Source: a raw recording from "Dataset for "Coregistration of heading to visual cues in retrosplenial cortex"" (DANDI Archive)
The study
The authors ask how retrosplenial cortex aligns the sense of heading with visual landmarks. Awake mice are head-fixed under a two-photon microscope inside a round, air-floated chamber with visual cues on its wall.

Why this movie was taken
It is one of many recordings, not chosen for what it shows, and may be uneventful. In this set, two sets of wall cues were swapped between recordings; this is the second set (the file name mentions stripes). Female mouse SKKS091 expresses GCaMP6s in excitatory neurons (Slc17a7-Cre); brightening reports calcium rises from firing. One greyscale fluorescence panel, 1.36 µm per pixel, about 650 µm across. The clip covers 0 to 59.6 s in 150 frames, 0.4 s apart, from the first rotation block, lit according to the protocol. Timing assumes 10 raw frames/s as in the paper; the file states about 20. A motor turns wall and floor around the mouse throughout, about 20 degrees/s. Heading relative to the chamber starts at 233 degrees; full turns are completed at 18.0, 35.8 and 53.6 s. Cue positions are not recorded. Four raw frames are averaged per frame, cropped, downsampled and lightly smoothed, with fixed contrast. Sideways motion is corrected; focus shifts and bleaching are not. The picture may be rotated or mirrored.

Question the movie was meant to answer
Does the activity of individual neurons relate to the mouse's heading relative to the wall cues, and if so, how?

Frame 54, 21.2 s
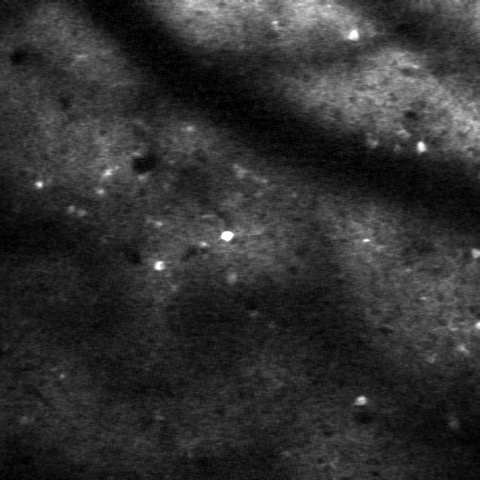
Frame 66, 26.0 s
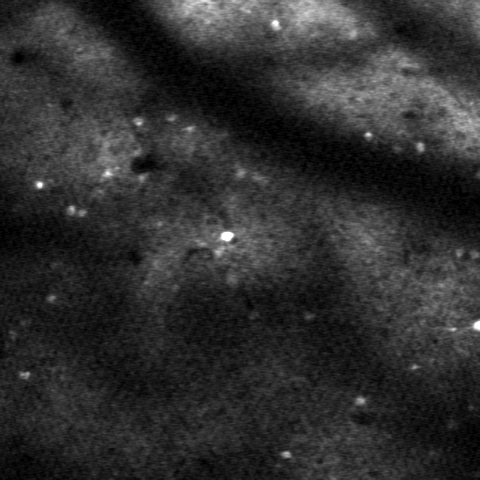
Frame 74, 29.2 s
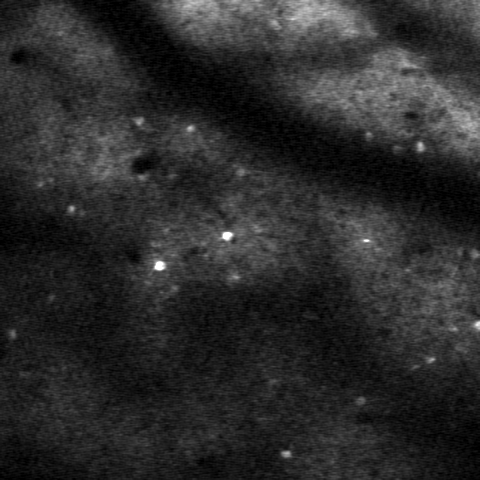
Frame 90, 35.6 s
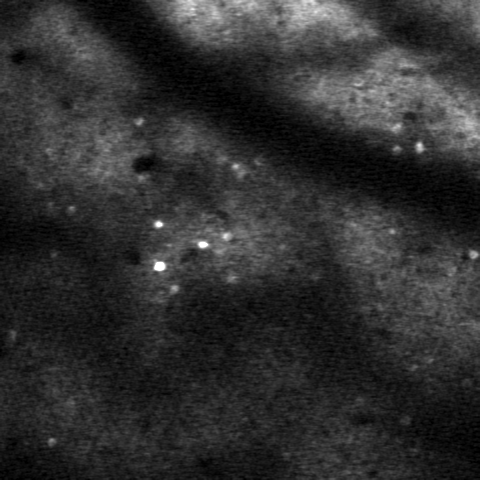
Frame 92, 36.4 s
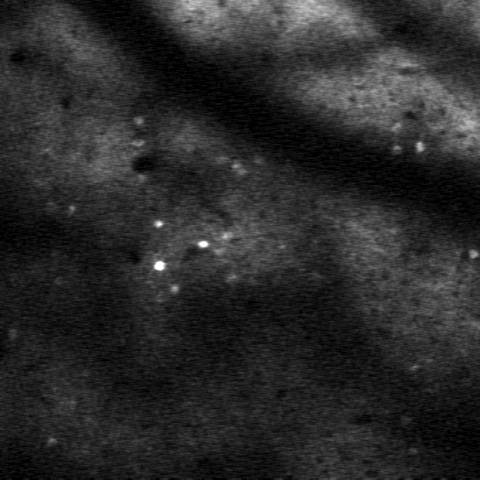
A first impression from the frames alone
A small group recruits in a similar order three times, at different headings and different tempos. Seen: the cell below and left leads or co-leads and the gapward cell comes last in each joint episode: about 20.8, then a peak at 21.6-22.4, then a peak near 23.4 s; 28.0, 31.2 and 32.4 s onward; and about 48.0, 48.0-48.8 and 48.8 s. These starts fall about 3, 10 and 12 s into their turns, so no single heading triggers them. The spread from first to last shrinks from several seconds to about one. On turn one, with the lower-left cell silent, the neighbour (11-15 s) still precedes the gapward cell (visible at about 14-17 s). The notes treated these cells singly or as sharing drive, not as an ordered sequence. Inference: an internally generated assembly sequence with variable tempo, running alongside heading coding, would fit; so would shared slow drive with different thresholds. Weaknesses: the first episode compares onset with peaks, the first two cells are tied in the third episode, and the cells were picked after the fact.

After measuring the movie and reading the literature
Three neurons light up together; order is unproven
Three nearby brain cells in a mouse watching its surroundings turn tend to brighten in the same periods, in both recordings of this field, but a fixed firing order among them is not established: one cell may lead in the first recording, and no reliable order is seen in the second.

The decisive test, blind onsets at full frame rate over the whole recording, could not be run; this clip has three joint episodes. What follows is narrower than either 'sequence' or 'no order'.

The group is real. Three cells 57-67 µm apart rise and fall together (3 of 3 pairs, r 0.60-0.75; 0.56-0.72 after removing motion, focus and background), although the lower-left/gapward pair is borderline against shifted traces (p 0.052). The central cell goes the other way.

The order is mixed. For the reader: half-rises run lower-left, neighbour, gapward in three of three episodes, an automatic detector agrees in two of three with one tie, and on rises alone the lower-left cell leads both partners (p 0.039 and 0.008). Against: at 20.8 s all three brighten in one frame; the neighbour steps first at 47.6 s; the lead is absent or mixed in the other four trace types; and neighbour and gapward cell have no consistent order (2 first, 1 tie, 3 second). The cells were picked after the fact and five trace types were tried, so p 0.008 is weak. A possible leading cell survives; a three-step sequence does not.

The starts are not clearly independent of heading. Neighbour and gapward cell step up at 113°, 134° and 115-123° on three of three turns, with 20.8 s (290°) as an exception. Statistics are p 0.007 after hand-picking, 0.035 for the neighbour alone, and no support for the gapward cell.

In the one other movie of this field, whose log shows a fixed heading (stopped chamber or failed encoder), 3 of 3 pairs are again correlated, 0.35-0.51, peaking at lag zero; an imposed lag was recovered. No lead is significant there, though lower-left over neighbour comes near (p 0.063-0.071). In the main field, 57 of 936 triples keep the same last cell, chance being 58.3.

Could processing make this? Averaging four raw frames hides leads under 0.4 s, so 'same frame' is not 'simultaneous'; clipping of the bright lower-left cell (up to 91% of its pixels) distorts its peak; a one-minute excerpt gives few episodes. Averaging cannot create the co-activity, which survives regression in both movies.

Co-active cortical groups that last are known (PMC8376248, opened), as are location-tied retrosplenial sequences (PMC5557927, opened). The source text read reports no co-activation order. New is only this triple.

Seen: joint activity in two of two movies, mixed order. Untested: shared input, arousal, movement, wiring.

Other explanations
1. A as a leading cell, B and C unordered (partial sequence): main-movie rises support it (2 of 2 A pairs), other trace types mostly do not, rec_16005675 does not reach significance. About 15%.
2. Full A→B→C internally generated sequence with variable tempo: B-C order is inconsistent (2/1/3), ties at 20.8 s, lag 0 in rec_16005675. About 5%.
3. Heading-locked responses as sole cause: 3 of 3 turns have a B/C step at 113-134°, but the 20.8 s episode, the 31-44 s plateau and low reliability oppose it. About 12%; as a contributor about 35%.
4. Focus, motion or cross-talk: opposed by checks. About 3%.
5. Arousal or paw movement driving this subset: not separable from shared input without behaviour data.

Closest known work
Nearest opened: PMC8376248. Same: groups of awake mouse cortical cells stay co-active across sessions and conditions. Differs: visual cortex, whole ensembles over weeks, no rotation. Left as new: only one retrosplenial triple seen in two one-minute clips.
PMC5557927 (opened): retrosplenial cells fire in reproducible sequences in movement, not stillness. Differs: tied to treadmill location.
PMC10082791 (opened): the source; heading tuning and coherent remapping.
PMC10156782 (abstract only): synchronized assemblies in awake superficial cortex.

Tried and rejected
Ordered-triple count: 50,495 against 49,583-55,578 in shifted data; too insensitive alone. Last-cell test: at chance. Focus, background and residual motion as causes. Strict heading tuning as sole cause. A field-wide rule of preserved correlations: weak over 44 matched cells (Spearman 0.08). Added on review: nuisance regression of the main movie, lead asymmetry on five trace types in both movies with a delayed-trace control, and pairwise order at three detector settings; this weakened my earlier statement that starts are simply simultaneous.

